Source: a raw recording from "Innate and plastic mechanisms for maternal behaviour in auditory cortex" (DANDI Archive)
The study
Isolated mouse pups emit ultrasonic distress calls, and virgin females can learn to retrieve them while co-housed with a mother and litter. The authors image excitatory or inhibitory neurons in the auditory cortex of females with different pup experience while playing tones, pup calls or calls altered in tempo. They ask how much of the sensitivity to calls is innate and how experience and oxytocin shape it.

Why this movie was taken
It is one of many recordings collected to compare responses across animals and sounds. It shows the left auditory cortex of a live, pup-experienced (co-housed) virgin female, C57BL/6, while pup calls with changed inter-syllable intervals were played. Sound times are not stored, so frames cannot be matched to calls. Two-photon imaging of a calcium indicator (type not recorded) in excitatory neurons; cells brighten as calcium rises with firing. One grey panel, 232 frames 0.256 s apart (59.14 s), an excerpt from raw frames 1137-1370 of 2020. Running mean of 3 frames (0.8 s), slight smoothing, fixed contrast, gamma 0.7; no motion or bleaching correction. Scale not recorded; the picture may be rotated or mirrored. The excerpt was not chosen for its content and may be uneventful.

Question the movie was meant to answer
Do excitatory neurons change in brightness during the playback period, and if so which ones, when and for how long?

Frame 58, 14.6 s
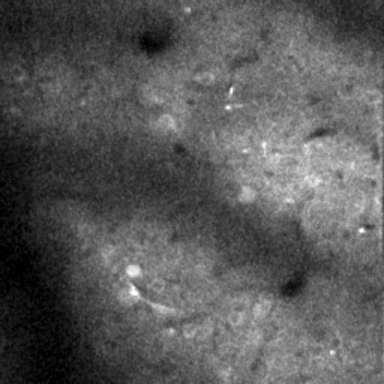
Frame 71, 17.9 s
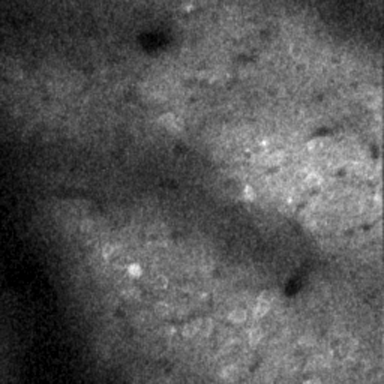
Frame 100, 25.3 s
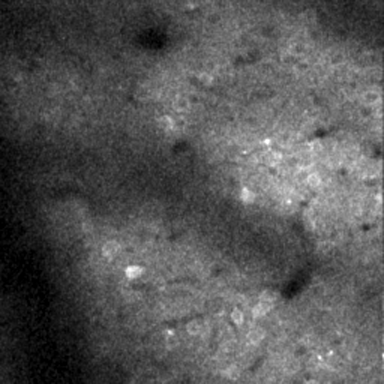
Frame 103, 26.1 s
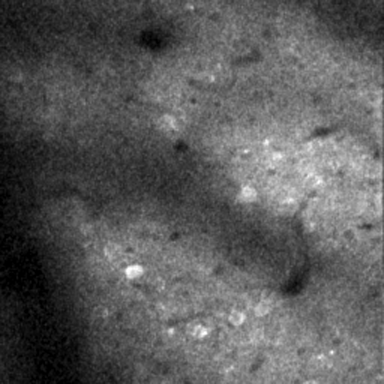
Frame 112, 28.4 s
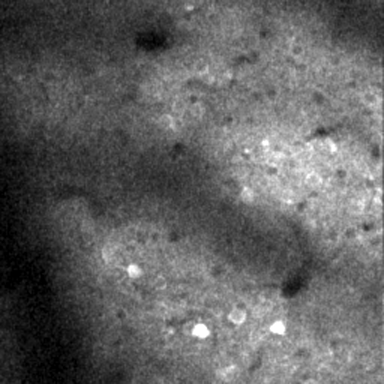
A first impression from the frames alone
The ratio of dendritic to somatic calcium differs between bursts of the same neuron. Seen: near 10.0 s and at 47.1-47.4 s the long dendrite is conspicuous while the soma is only a pale outline; near 14.6, 50.7 and 54.0 s soma and dendrite are both bright. Known: dendritic calcium can come from back-propagating spikes or from local regenerative events, and thin processes clear calcium faster. Inference: some episodes may be dominated by dendritic events with little somatic output, others by somatic bursts. This goes beyond the dendrite-fades-first observation. A tilted cell moving through the section could also change the ratio.

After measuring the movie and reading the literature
Dendrite fades before cell body in every burst
In all five bursts of one nerve cell, its long branch faded faster than its body, so pictures showing a bright branch and a dim body were mostly taken early in a burst and do not show a different kind of burst.

The tests that could settle this, unaveraged frames and volumetric imaging, cannot be run here, and event-level claims rest on five bursts of one neuron.

The first reader saw the long dendrite lit with a pale soma at 10.0 s and 47.1-47.4 s, and both lit at 14.6, 50.7 and 54.0 s. Those pictures are correct but sample different moments of a burst: the first two are rising frames, the others fall at or after the dendrite's peak. Three frames after 10.0 s the soma is bright too.

Dendritic signal decays in 0.8-1.0 s and somatic signal in 2-4 s. Same-frame dendrite brightness explains 38% of somatic variance; passed through one slow filter with one gain it explains 88%. Time-shifted dendrite traces do much worse. A reverse filter fits almost as well, so cause and direction are not shown.

Compared peak to peak, four of five bursts have ratios of 0.69-0.91, including the 10.0 s burst; the 47 s burst is 0.41±0.14 and lowest with four soma regions. Against a separate event type: its soma rises by about four noise sd, the upper process lights with it, and its gain in the kinetic model is only 20% lower, within noise (p = 0.22). For it: gains across bursts vary a little more than noise (p = 0.04), and held-out prediction overshoots this soma peak. Plane covariates remove the overall excess (p = 0.41) and beat 219 of 220 time shifts, so movement probably contributes; but they are flexible, help only three of five held-out bursts, and leave the 47 s burst unchanged.

In three other movies, 9 of 12 chosen cells fit the slow-filter rule, well above most mismatched pairs. Three do not. One of them, in rec_15980974, has two dendrite events with little soma signal: a lead, in one cell and one plane.

The 3-frame mean treats both parts alike and cannot create the decay difference, though it hides onset order. The short excerpt limits the number of bursts.

Slower somatic kinetics, and the need to compare single peaks, are stated in PMC6974354, where nearly all tuft events had a somatic partner; PMC6821494 handles it with a fitted decay. The source paper could not be opened; its record does not mention dendrites.

Conclusion: the ratio changes from frame to frame mainly because the two compartments differ in speed, which is known. Distinct dendritic and somatic bursts are not supported in this neuron, but a modest difference in one of five bursts is not excluded.

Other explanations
1. Dendrite-dominated event with little somatic output. For: E3 has the lowest peak ratio with 4 of 4 soma regions. Against: soma rises in 5 of 5 bursts; the upper and proximal processes light in E3 too; E3 gain change is within noise. About 0.07 in this neuron.

2. Tilted cell moving through the section. For: E3 follows the largest displacement and the poorest plane match in the movie (frames 180-181, 0.66); the dendrite changes shape between bursts; plane covariates beat 219 of 220 time shifts. Against: they leave E3's gain unchanged (-20% with and without), so movement does not explain E3 in particular; it does not give an onset-to-tail trend. About 0.5 as a contributor.

3. Indicator or spike-number nonlinearity. For: E3 has the smallest soma signal; another cell's smaller event also has a lower ratio (I2: 1.12 against 1.71). Against: E2 has an equally small dendrite peak and no low ratio, though on residual soma signal. About 0.35 as a contributor.

4. Overlapping cells. Against: dendrite, proximal process and soma look continuous and are co-active in 5 of 5 bursts; not proved in three dimensions. About 0.05.

5. Display, averaging or excerpting. Gamma was inverted and clipping is negligible. The 3-frame (0.8 s) mean acts equally on both parts, so it cannot make one decay slower, but it blurs onset order and short decays. The excerpt gives only five bursts, which limits event-level tests. No motion correction: rival 2. About 0.02 as the main cause.

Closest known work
Nearest: PMC6974354 (passages read). V1 layer 5, GCaMP6s, soma, trunk and tuft. Same: rise and decay slower in soma than dendrite, so individual peaks were compared; peaks highly correlated across compartments; 1.4% of tuft events lacked a somatic partner. Differs: two planes, reconstructed cells, visual cortex. Left as new here: nothing in principle, only an example in auditory cortex.

PMC6821494 (passages read). Motor cortex dendrites imaged with the soma at 15 Hz. Same: most dendritic transients coincide with global events; different decay times handled by fitting a deconvolved reference with its own amplitude and decay. It notes that dendritic amplitude may still be modulated during global events. Differs: task behaviour, spine-level question.

PMC9233502 (passages read). Tuft and basal dendrites of layer 2/3 cells in auditory cortex; studies learning-related differences, not single-event ratios in the passages read.

PMC8979587 (abstract only). Branch-specific failure of spike-driven calcium influx in layer 2/3 cells.

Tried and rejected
Fixed box for the dendrite: it moves sideways, so a ridge-following measure was used. Onset order: half-rise differs by 0-1 frame, below the 3-frame mean, so no order is claimed. Branch-specific activity: the lower-right branch looked weak in E2 and E3 with fixed boxes, but by ridge E1 is equally weak (230, 237, 273), so it was dropped. Second main-movie neuron at (304,203): clips, traces unreadable. Cells C and L: the chosen process does not follow the soma, possibly another cell's. First form of the axial claim, 'movement explains what remains': weakened, because a separate E3 gain is -20% with or without it.

